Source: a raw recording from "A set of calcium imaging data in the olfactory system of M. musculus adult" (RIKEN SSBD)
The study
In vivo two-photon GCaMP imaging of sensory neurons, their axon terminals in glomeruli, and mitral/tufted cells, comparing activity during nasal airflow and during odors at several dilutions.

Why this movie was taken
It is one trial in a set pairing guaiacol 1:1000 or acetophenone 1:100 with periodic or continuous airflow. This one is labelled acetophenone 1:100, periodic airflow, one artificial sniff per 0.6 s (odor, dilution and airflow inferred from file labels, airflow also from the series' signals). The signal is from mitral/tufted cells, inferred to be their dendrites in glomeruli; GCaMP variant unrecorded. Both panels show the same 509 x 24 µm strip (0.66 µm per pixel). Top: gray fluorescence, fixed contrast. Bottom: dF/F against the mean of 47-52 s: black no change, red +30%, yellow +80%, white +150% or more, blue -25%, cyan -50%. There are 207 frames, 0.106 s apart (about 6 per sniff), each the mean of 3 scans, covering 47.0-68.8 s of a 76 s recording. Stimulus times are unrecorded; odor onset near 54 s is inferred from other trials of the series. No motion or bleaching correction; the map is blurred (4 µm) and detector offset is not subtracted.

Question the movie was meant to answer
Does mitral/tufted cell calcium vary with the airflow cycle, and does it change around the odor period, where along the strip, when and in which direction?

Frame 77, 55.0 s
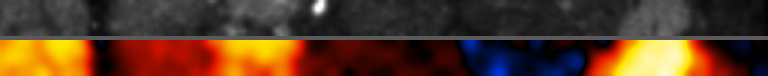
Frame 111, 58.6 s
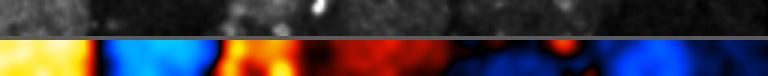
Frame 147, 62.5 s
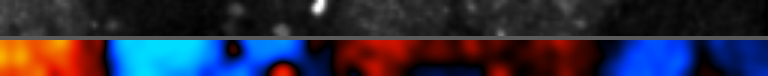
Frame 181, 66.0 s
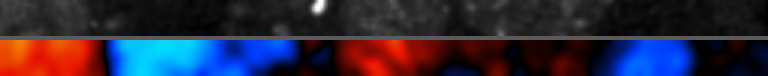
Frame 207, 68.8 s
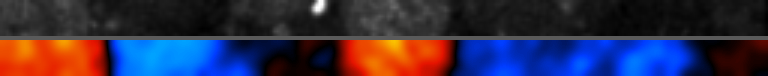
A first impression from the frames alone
Two glomeruli that pulse together trade strength over seconds: the near end wanes while the middle glomerulus catches up. Seen: the two rise together, yet their relative size changes. Near 63.7 s the near end is several times above the middle glomerulus; at 66.0 s the gap is smaller; by 68.2-68.8 s they are nearly equal. Noted peaks also run oppositely: near end 58, 80, 90, 75, 54%; middle about 54, 30, then about 53 and 43-50%. A shared airflow change or a uniform fade of residual odor would scale both in parallel. Inference: each glomerulus has its own after-effect clock, or a strong near end suppresses the middle through interglomerular inhibition and releases it as it weakens.

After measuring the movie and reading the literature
Odor after-pulses fade faster in one glomerulus
In two of two trials, after acetophenone ended, two mouse glomeruli kept pulsing with the artificial sniff; over about five seconds one weakened by roughly 30-40% while the other held level or fell less, so their balance shifted without a true see-saw.

First, what cannot be tested here: there is no odor sensor, flow trace, sensory-axon signal or silencing experiment, so every mechanism below is inferred. All counts concern one pair of glomeruli in apparently one field.

When acetophenone ends near 60.5 s, the near-end glomerulus (A) and the middle one (M) almost stop pulsing for about a second, then resume at 4-5 times their pre-odor size. The first reader saw their balance change and proposed separate after-effect clocks or release of M from A's inhibition.

The changing balance is real in 2 of 2 acetophenone periodic trials. With every sample fitted at the sniff period in raw fluorescence, M/A rises 1.37-fold and 1.45-fold; three window choices agree and the pre-odor null is flat. An airflow-driven glomerulus (P), a bright spot and position are stable. In guaiacol the ratio change is not significant, though it leans the same way (1.05-1.25).

The trade is not real. A loses roughly 30-40%; M falls by under 20% in one trial and holds in the other. Opposite movement is clear only in the first post-odor sniffs, and afterward A and M show no negative correlation, though ten sniffs per trial give low power. The gap at 63.7 s is a frame on a falling flank.

Lateral release is poorly supported. In continuous trial 34, M is most suppressed (-44%) when A is at baseline, and both then rise together. In periodic trials M's floor climbs steadily. A waning drive, seen plainly in A and offset in M by recovery from its own suppression, is simpler.

The after-pulses also move in time. Against the simultaneous P signal, A goes from about +120 ms before odor to -190 ms after, and M from about +175 to -183 ms, in 2 of 2 acetophenone periodic trials and 0 of 2 guaiacol trials. The 0.106 s frame averaging acts on all glomeruli alike and cannot create this. Relative to odor-time pulses the move is about half a cycle by clock extrapolation, but only 0.3 cycle against P, which itself shifts during odor. Residual odor arriving at a different part of the airflow cycle fits this, with overlapping retronasal maps and recognised carry-over as background. Against it, A and M rise slowly under continuous flow instead of washing out, which leaves room for a central after-effect.

The nearest paper opened, PMC8059884, already reports glomerulus-specific slow dynamics, including slow return after offset. What remains is the moved, unequal after-pulses in this pair. The source paper was not available and may already plot them. An odor sensor in the nasal stream with sensory-axon imaging would decide.

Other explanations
1. A suppresses M and releases it on waning (about 8%). For: ratio shift; opposite movement of the first sniffs. Against: in trial 34 M is most suppressed (-44%) with A at baseline (-7%), then both rise together; no negative A-M correlation (only 10 sniffs each); M does not grow while A drops by a third. The deciding test, silencing A, cannot be run.

2. Central after-effect (odor afterimage, raised gain to airflow) with glomerulus-specific time courses (about 25%). For: slow rise in continuous trial 34. It must explain the timing move in odor-excited glomeruli while P keeps its phase; inhibition could rephase them. The deciding tests (odor sensor, sensory axons) cannot be run.

3. One uniformly fading drive through fixed, different dose-response curves (about 8%). Against as the sole cause: M was 13.8 with A at 9.4, then 7.9 with A at 11.9. After 63 s alone it is hard to exclude.

4. Artefact (about 4%). Sampling slip and dF/F scaling exaggerate the first reader's frames, but the trend survives all-sample fits, raw F, column-wise analysis, three window choices, a pre-odor null, drift of at most 0.15 px and a stable bright spot.

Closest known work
Nearest: PMC8059884 (opened by passages), glutamate input to mitral/tufted glomeruli over repeated inhalations. Same: glomerulus-specific slow dynamics (adapting, facilitating, slow return after offset), relative patterns changing over time. Left as new: large sniff-locked pulses after odor, with moved timing and a ratio that shifts, in one pair of glomeruli.

PMC6597857 (opened by passages): artificial inhalation; used late interstimulus sniffs 'to ensure that all odorant had cleared from the nose', so carry-over is a recognised concern.
PMC3626767 (opened by passages): retronasal glomerular inputs overlap orthonasal ones, weaker, right-shifted; makes reverse-flow after-pulses plausible, does not test them.
PMC3578271 (opened by passages): OFF responses in juxtaglomerular neurons; different cells.
PMC4585128 (opened by passages): 30 s odor depresses later responses for minutes; adaptation, not after-pulsing.
PMC6367436 (opened by passages): strong lateral inhibition infrequent (about 5% of surrounding glomeruli), lowering the prior for rival 1.
PMC13116878 (opened by passages): stable glomerulus-specific basal activity partly airflow-driven; no post-odor pulsing in the passages.
PMC3761593 (Patterson 2013, odor afterimage): not in the open collection; a lead only.

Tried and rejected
Reciprocal envelope: not supported. Constant ratio/uniform fade: rejected. Fading airflow: not supported, P steady. Drift, repeated frames, bleaching: rejected. Window choice: three pairs agree; pre-odor null is flat. A needed for M's suppression: not supported by trial 34. My first report said guaiacol showed no ratio change; it is not significant but leans the same way. 'About half a cycle from odor phase' now carries its P-referenced value, 0.3 cycle. First script failed on Python 3.9 syntax, rerun. The first reader's 58, 80, 90, 75, 54% vs 54, 30, 53, 43-50% were not reproduced: with all frames A peaks run 137, 193, 210, 216, 202% and M 108, 59, 88, 83, 109%.

